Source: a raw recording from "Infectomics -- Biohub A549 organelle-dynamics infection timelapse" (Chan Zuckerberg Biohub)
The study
Live A549 human lung adenocarcinoma cells carrying fluorescent reporters were filmed in 3D on Mantis, a label-free and light-sheet microscope, to follow organelles over time with and without virus. With this marker, 9 fields are uninfected (well A2) and 45 are Zika-infected (MOI 5; five wells).

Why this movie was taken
It is one of the uninfected control fields, with no virus or vehicle added; it was not chosen for what it shows. Left: fluorescence, green = SEC61B (endoplasmic reticulum), magenta = pAL17 (viral infection reporter). From general knowledge, not the record, such flavivirus sensors are anchored in the ER and enter the nucleus once the viral protease cuts them. Right: label-free phase of the same field, one plane. 57 frames, 30 min apart, 5 to 33 h after the other wells were infected; 0.260 µm per pixel. Nine frames are empty in the archive and black. Fluorescence is a projection that may miss part of the cells' depth, shown at fixed contrast with gamma 0.7; bright parts can saturate. Bleaching, drift and focus are uncorrected. Fields of one well may overlap.

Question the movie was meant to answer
Without virus, what do the cells, their ER signal and the reporter's level and location do over this period?

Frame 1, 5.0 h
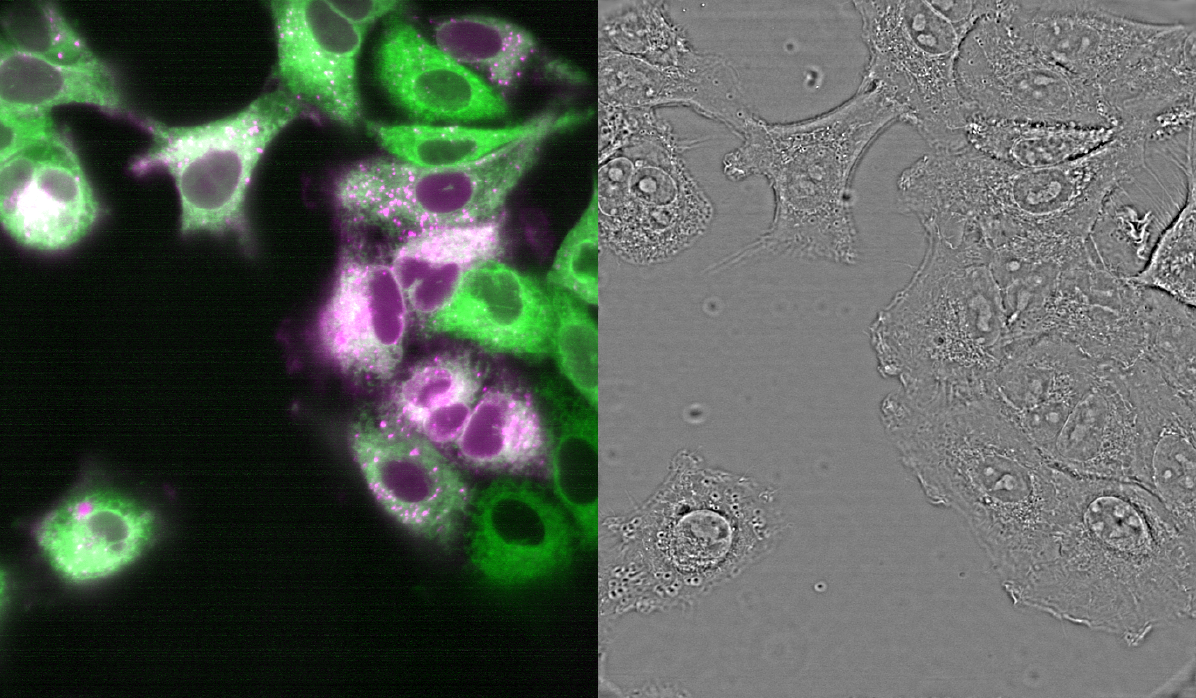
These are A549 lung adenocarcinoma cells, epithelial cells that spread and crawl as loose islands. SEC61B, a subunit of the ER translocon, marks the membrane network where secretory and membrane proteins are made, and the nuclear envelope continuous with it. Zika would remodel this membrane into replication sites. The pAL17 sensor probably sits in the ER until viral protease cuts it and frees a fragment to enter the nucleus; a published sensor of that design stayed at the ER in uninfected cells (PMC9640912). With no virus here, the field tests how sensor and ER behave by themselves.

The cells look healthy and attached: an island with thin, ruffled lamellae faces open substrate, nucleoli are distinct, and one isolated cell is rich in vesicles or vacuoles. SEC61B is dense around nuclei, thins outward and outlines the nuclear rim. Sensor level varies greatly between neighbours, probably from uneven expression.

Sensor is mainly cytoplasmic and traces the nuclear rim, as an uncut ER-anchored protein should. Nuclei of strong expressers stand out in the overlay mostly because SEC61B is absent there; their sensor is at most about half the cytoplasmic level. That still exceeds the SEC61B share over the same nuclei, so a small free pool or sensor in non-ER membrane above and below the nucleus is likely. The bridging cell, as sensor-rich as several of them, shows no such excess. Sensor puncta may be lysosomes or aggregates. Thin lines inside some nuclei, and one deeply cleft nucleus, suggest folds of the envelope.

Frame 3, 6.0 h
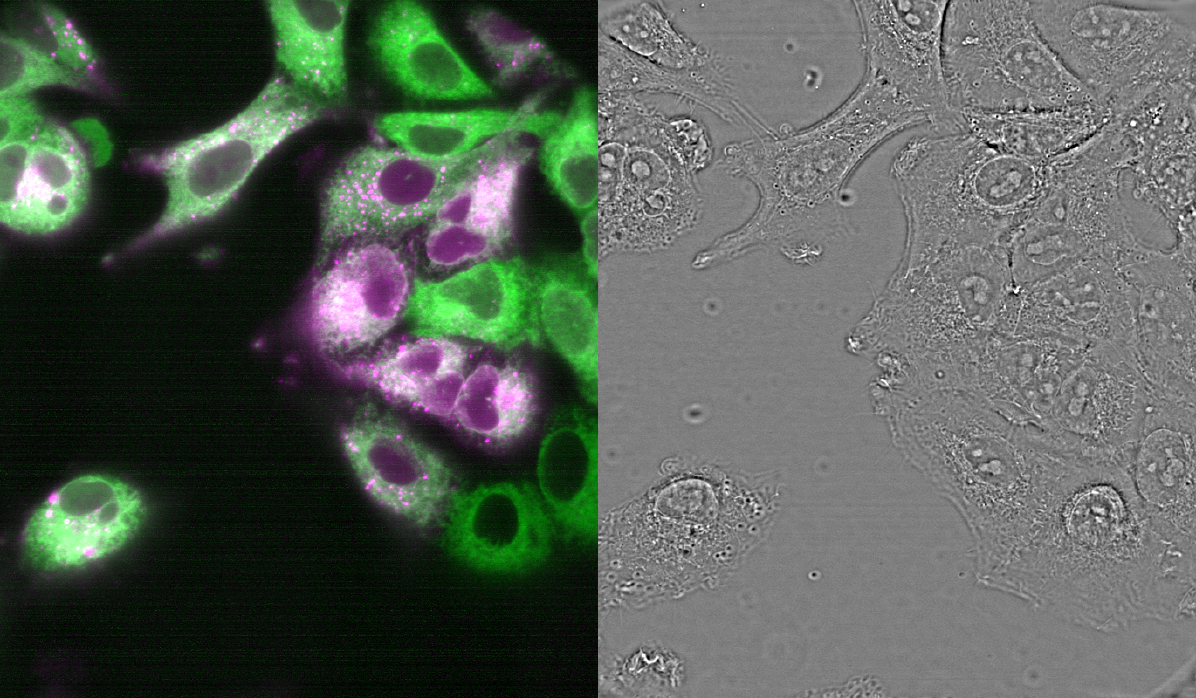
The cells are crawling and reshaping while the sensor keeps its distribution, as expected of uninfected epithelial cells. The cell bridging the gap between islands draws in its broad body and stretches a thin process into open substrate, its ER and nucleus elongating with it. At the island margin, a strong expresser's lamella ruffles, then narrows to a pointed tip, while its nucleus changes from a slim to a broad oval, probably because traction or squeezing from neighbours eases.

The cleft nucleus now appears as two unequal lobes. No rounding or chromosome condensation is seen, so this is probably a lobed nucleus deforming or turning, perhaps with a hidden bridge, and not mitosis. The line inside the nucleus just above it persists throughout, supporting an envelope fold.

Sensor stays mainly cytoplasmic, with only a weak nuclear share in the strong expressers. It also reaches thin lamellae where SEC61B is scarce, which favours a minor pool outside the ER, either soluble or at the plasma membrane. A soluble pool could enter the nucleus; plasma membrane lying over and under it could also add signal.

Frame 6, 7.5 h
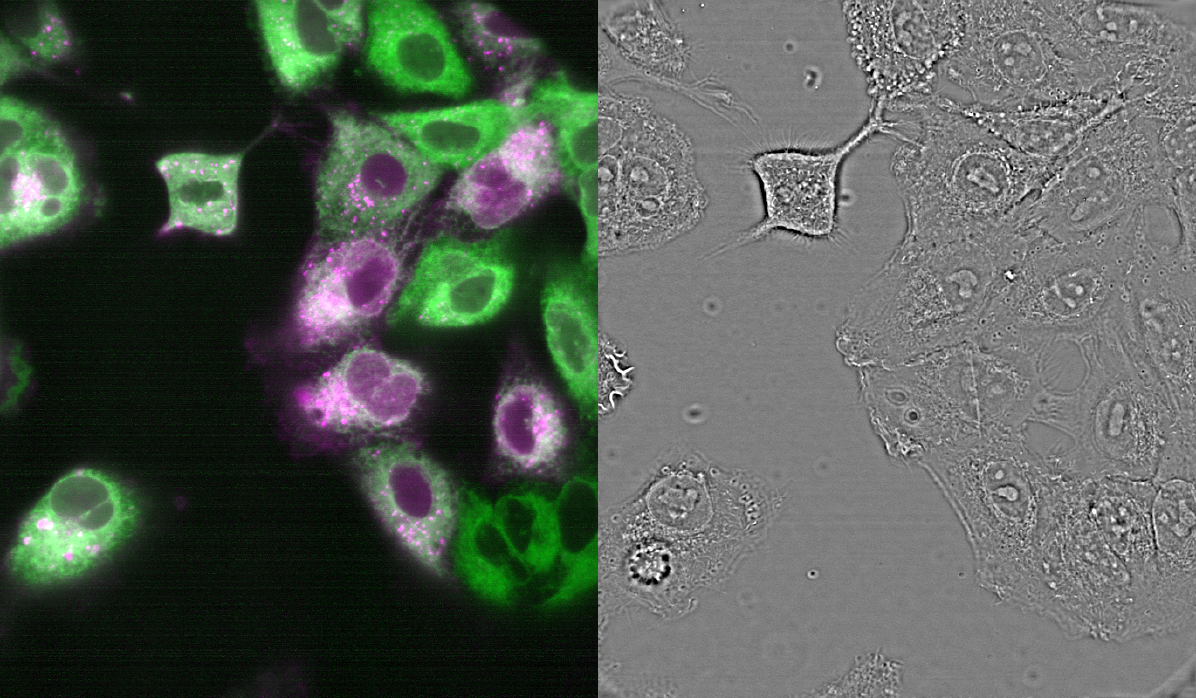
Two cells appear to be going through mitosis, so these uninfected cells are probably still cycling. The bridging cell keeps its oval nucleus until 7.0 h, then by 7.5 h contracts to a compact square held by thin retraction fibres and its long tether. Its nuclear outline has vanished, and SEC61B now surrounds a dark bar, as expected when the envelope breaks down and ER is kept off aligning chromosomes; the sensor is kept off it too. Near the bottom of the island, a cell with little sensor is ahead: SEC61B pushes irregularly into its nuclear area at 6.5 h while retraction fibres fringe its edge, then two dark territories separate and the cell flattens again. That suggests division with little rounding, though cytokinesis is not resolved.

The two lobes of the cleft nucleus press back together, supporting deformation over division. A strong expresser crawls away from its neighbour, its sensor still mainly cytoplasmic.

A refractile, blebbed cluster drifts in from the left at 6.5 h and by 7.0 h sits beside the isolated vesicle-rich cell. It is probably the remnant of a dead cell.

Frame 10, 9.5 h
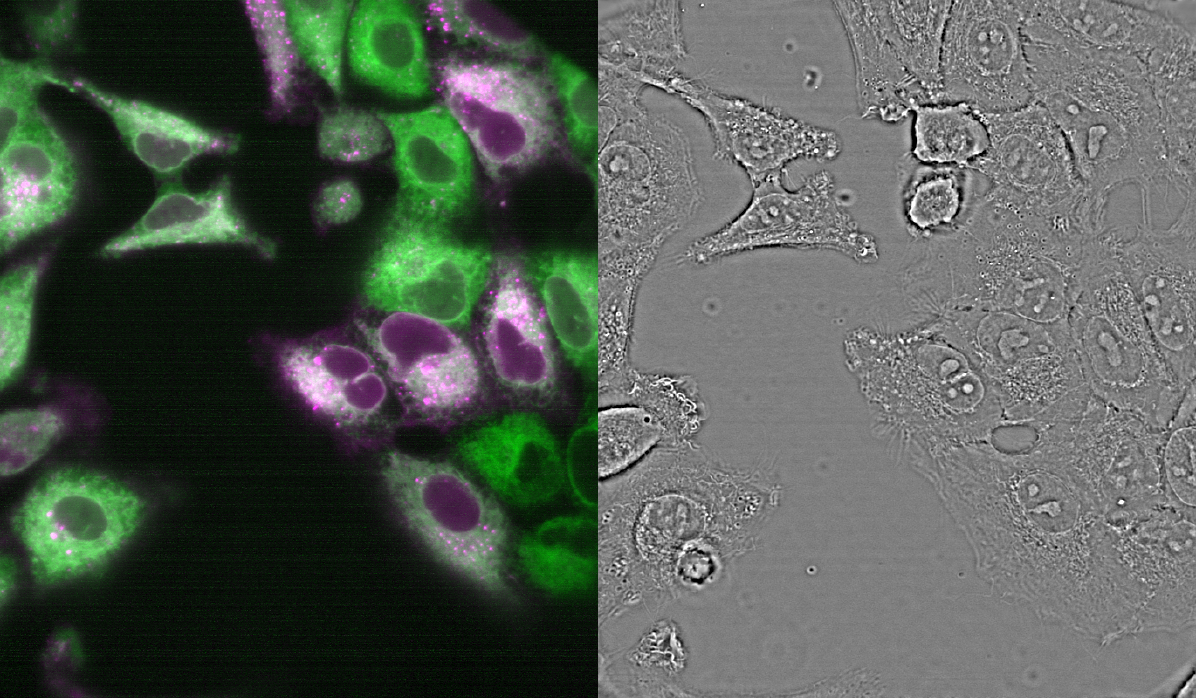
The bridging cell completes the division suspected at 7.5 h. Two daughters separate within half an hour, and by 8.5 h SEC61B again outlines a nucleus in each, as ER membrane rebuilds the envelope. They then spread and pull apart, one sending a long process to the neighbouring island, yet a narrow link still joins them at 9.5 h, probably an intercellular bridge awaiting abscission.

A second cell, at the island margin, narrows and retracts by 8.5 h with its nucleus and envelope fold intact. By 9.5 h two compact bodies lie in its place, both with SEC61B and sensor puncta but no clear nucleus. Recent mitosis is likeliest, though their unequal size and unresolved chromosomes leave fragmentation possible.

The first cleft nucleus has moved off to the upper right with its strong expresser. A different strong expresser at the lower island margin, whose nucleus already looked like a ring and a lobe at 5.0 h, now forms extra lobes, then two with an SEC61B-lined boundary; it is the cleft nucleus followed from here. Its neighbour's nucleus becomes deeply indented. The nuclei of both hold weaker sensor than the cytoplasm beside them, but more than their sparse SEC61B would predict, so a small nuclear pool remains possible.

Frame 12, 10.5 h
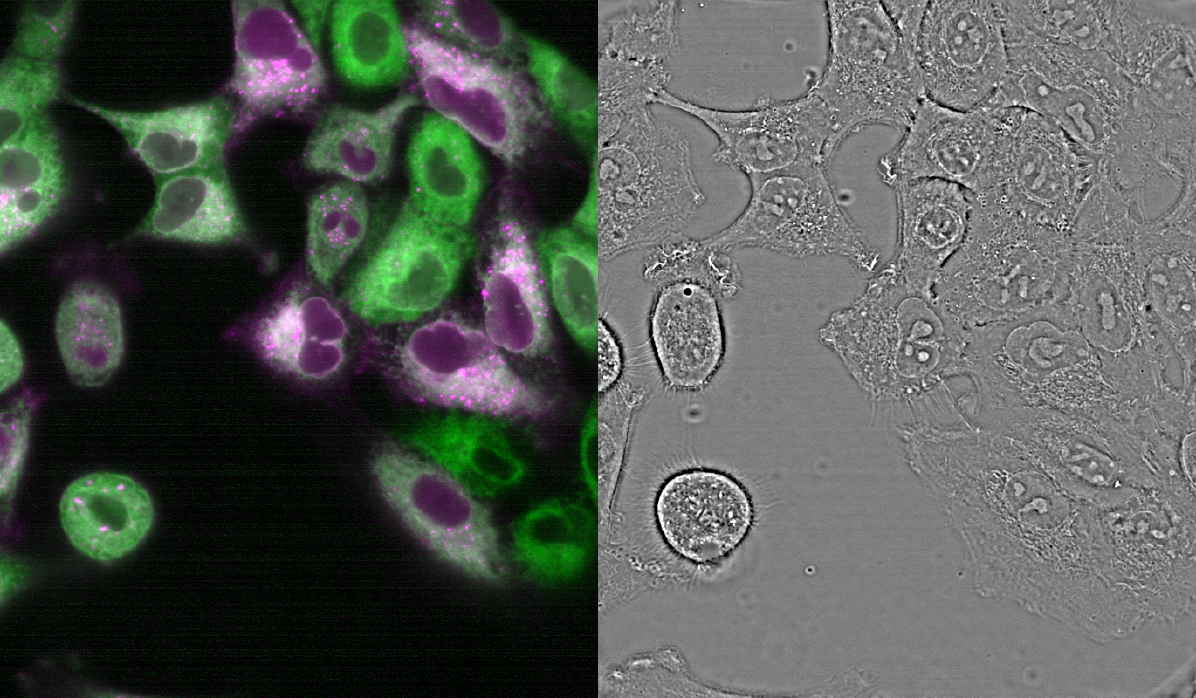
The second suspected division now reads as mitosis rather than fragmentation. Both compact bodies respread, and nuclei take shape in each by 10.5 h. In these young, irregular nuclei, sensor reaches roughly 0.55 to 0.75 of the surrounding cytoplasm, while SEC61B is only about a quarter. Some sensor therefore seems to be inside soon after division without virus, but it is not concentrated there; blur from these small, thick cells may add to it.

The isolated vesicle-rich cell enters mitosis. Its nucleus is intact at 9.5 h; at 10.0 h SEC61B fills most of the nuclear area around irregular dark patches, suggesting prometaphase. By 10.5 h the cell is round, held by retraction fibres, with SEC61B around a central dark bar, probably the metaphase plate. Sensor puncta ring the bar, as expected of organelles excluded from the chromosomes.

The first daughter pair regains broad contact instead of separating further. Nearby, a compact cell travels into the gap behind a ruffling lamella, its nucleus at the rear. The cleft nucleus stays lobed as its cell moves away from its neighbour.

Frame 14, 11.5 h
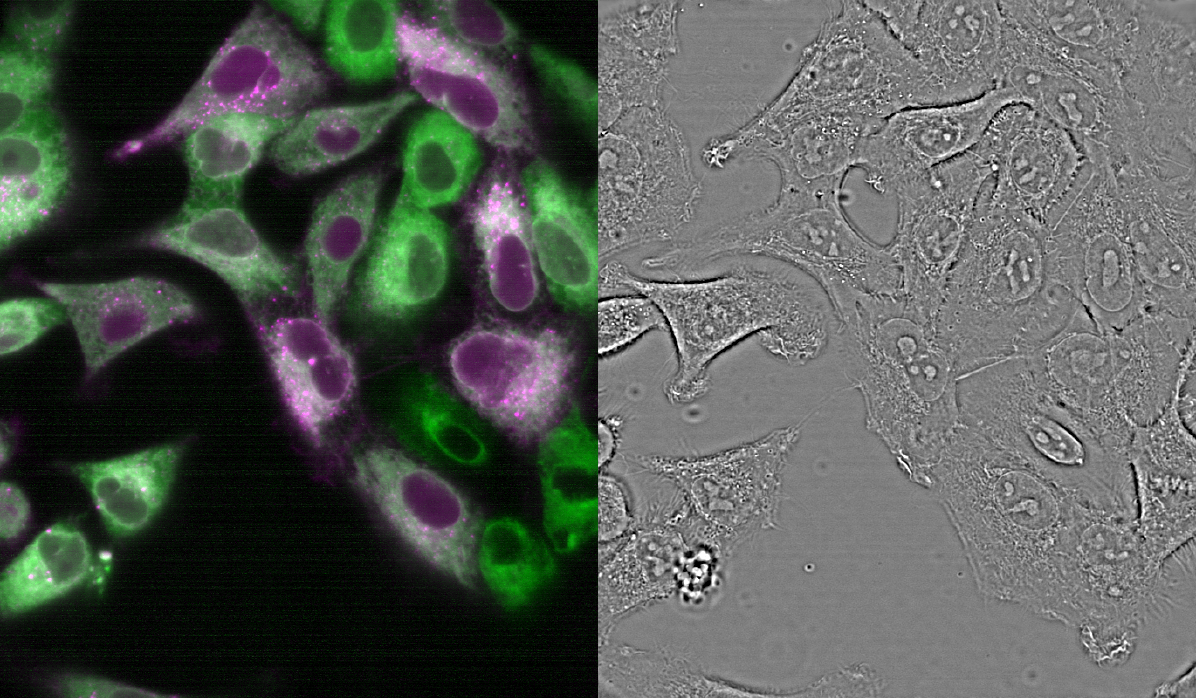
The isolated vesicle-rich cell completes mitosis, confirming the metaphase reading. Within half an hour it becomes two flattening daughters whose nuclei exclude most SEC61B, as expected once the envelope reforms. By 11.5 h they draw apart, one beside the refractile cluster, which carries SEC61B- and sensor-bright spots. The cluster had settled on the parent cell at 7.0 h, before mitosis, so it is probably the remnant of another, dead cell and not material shed in this division; both daughters look intact. Their young nuclei, like those of the first pair, hold no clear sensor excess although their cytoplasm is sensor-rich, so neither division nor high expression is enough to load a nucleus.

At the right margin, a low-sensor cell contracts around a dark bar with a matching plate in phase at 11.5 h, so it is probably in metaphase.

In the second pair, one nucleus goes from a split form around central puncta to a smooth oval, while its sister's stays indented. Such ring or kidney shapes are common as nuclei reform around the centrosome region.

The compact cell in the gap spreads into a triangle and shifts its lamella sideways. A strong expresser crawls in from the island, its sensor-rich, SEC61B-poor tip again favouring a pool outside the ER. The cleft nucleus keeps its fold as its cell elongates along the island edge.

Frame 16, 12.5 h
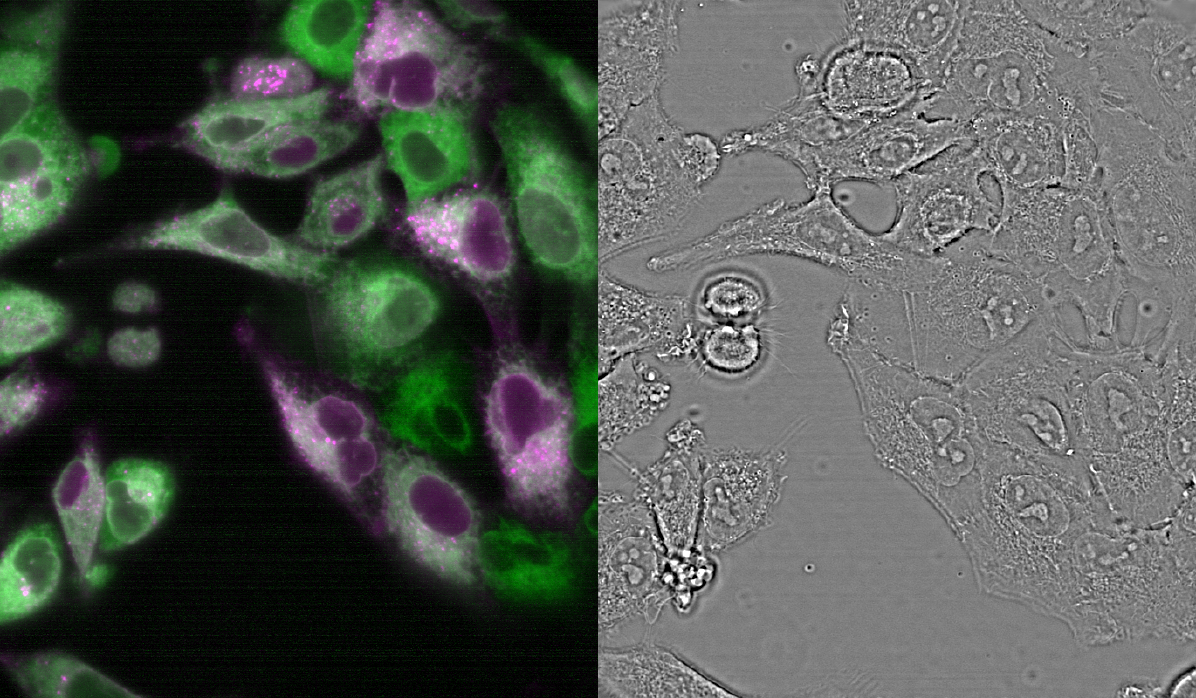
The compact migrating cell in the gap goes from spread to divided within an hour, another uninfected division. At 11.5 h it still has a distinct nucleus with faint sensor. By 12.0 h it is a sphere held by retraction fibres, with sensor and SEC61B spread through the cell and no nuclear outline, and by 12.5 h two round daughters lie side by side. Envelope breakdown probably mixes the compartments, but no chromosome-shaped sensor signal appears, which argues against tight chromatin binding.

The low-sensor cell at the right margin is two bodies by 12.0 h, so it divided too. The strong expresser at the upper margin rounds up by 12.5 h, leaving a thin trailing process, with bright sensor puncta clustered inside and no clear nucleus. It is probably entering mitosis, though no plate is visible.

The cell with the cleft nucleus reverses direction: its lower ruffle disappears and a sensor-rich, SEC61B-poor tip extends upward. Its nuclear lobes draw apart to a narrow junction, consistent with continued deformation. A rounded cell with an intact nucleus elongates between the vesicle-rich cell's daughters.

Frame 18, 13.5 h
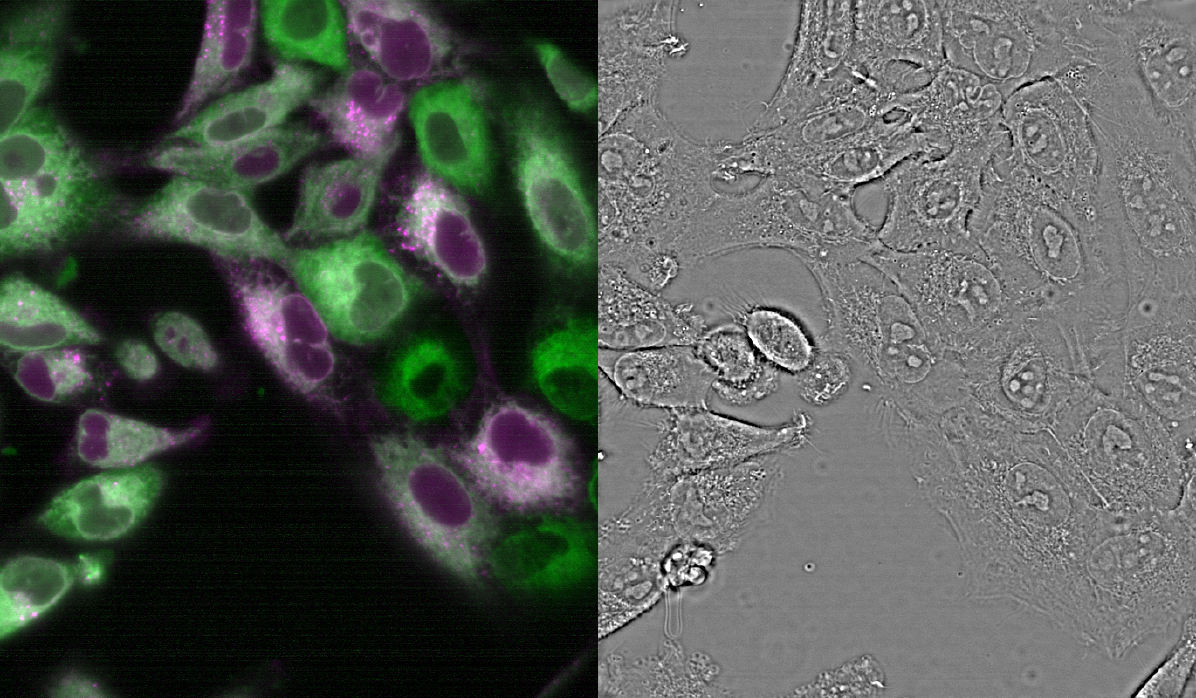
The upper-margin strong expresser was indeed in mitosis. By 13.0 h two separated cells lie where it rounded up, and by 13.5 h both, probably its daughters, have respread with re-formed nuclei, one of them lobed. The sensor returns to its interphase pattern within about an hour of rounding: puncta and cytoplasm bright, nuclei weaker.

The compact cell's daughters recover more slowly. Both stay refractile an hour after division, one briefly drawing into a teardrop, while faint lamellae spread around them. At 13.5 h one shows small SEC61B-poor patches with sensor just below the cytoplasmic level, perhaps a young irregular nucleus; its sister shows none clearly.

The cell between the vesicle-rich cell's daughters rounds by 13.0 h with its nucleus intact, then polarises toward open substrate, its sensor-rich tip leading and a now bilobed nucleus behind. This rounding belongs to migration, not mitosis. The cleft-nucleus cell crawls up against its neighbours, narrowing the gap; its lobes press together across an SEC61B-lined fold.

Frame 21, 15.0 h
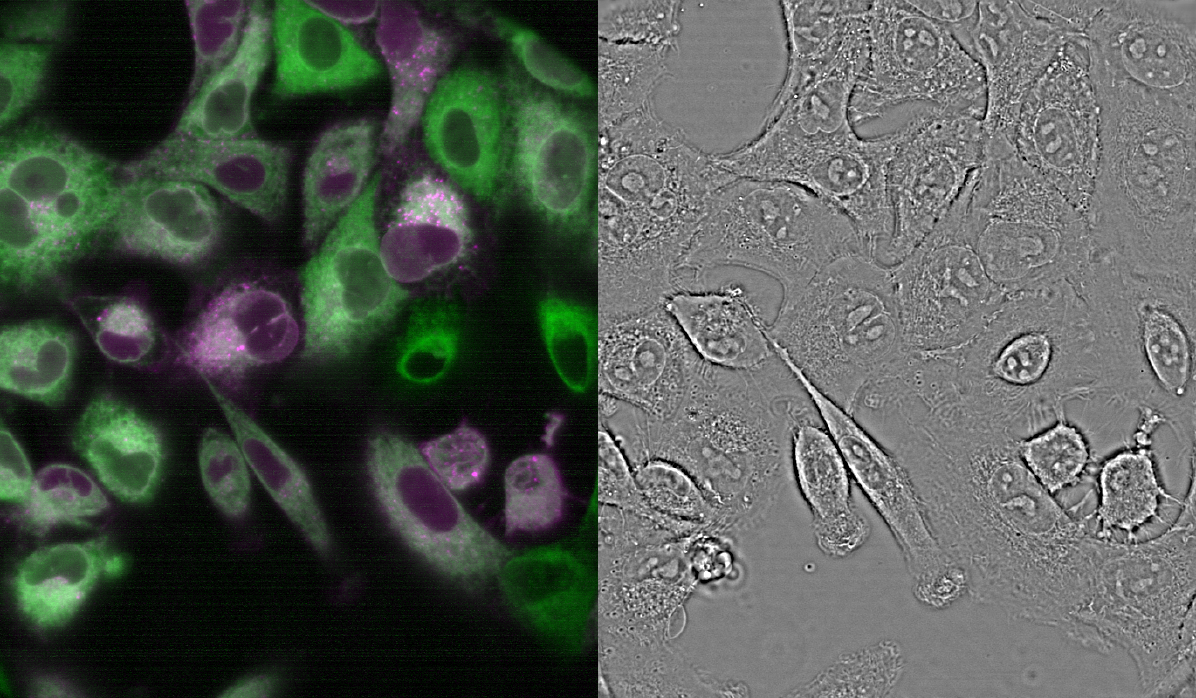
The compact cell's daughters finish re-establishing interphase nuclei. By 14.0 h both enclose SEC61B-poor patches; one has grown into a smooth oval nucleus by 14.5 h, while the sister's stays indented. Sensor there is about 0.65 to 0.8 of the surrounding cytoplasm, above the SEC61B share but never above the cytoplasm, so the rebuilt nuclei gain a modest pool at most. Nuclear recovery takes about 1.5 h after division here. The first daughter then migrates, a lamella leading and a long tail stretched behind.

A strong expresser on the open edge of the island enters and probably completes division within half an hour. It is spread with a clear nucleus at 14.5 h; by 15.0 h two compact cells with retraction fibres replace it, sensor diffuse and nuclear outlines gone.

The cell that had been polarised toward open substrate withdraws its tip and moves back toward the left margin, so its polarity was short-lived. A second strong expresser, which had lain beside it, climbs toward the cleft-nucleus cell and contracts there by 15.0 h. The cleft nucleus compacts, with its SEC61B-lined fold still crossing it. Two low-sensor cells become slimmer and refractile with intact nuclei, retracting or perhaps preparing to divide.

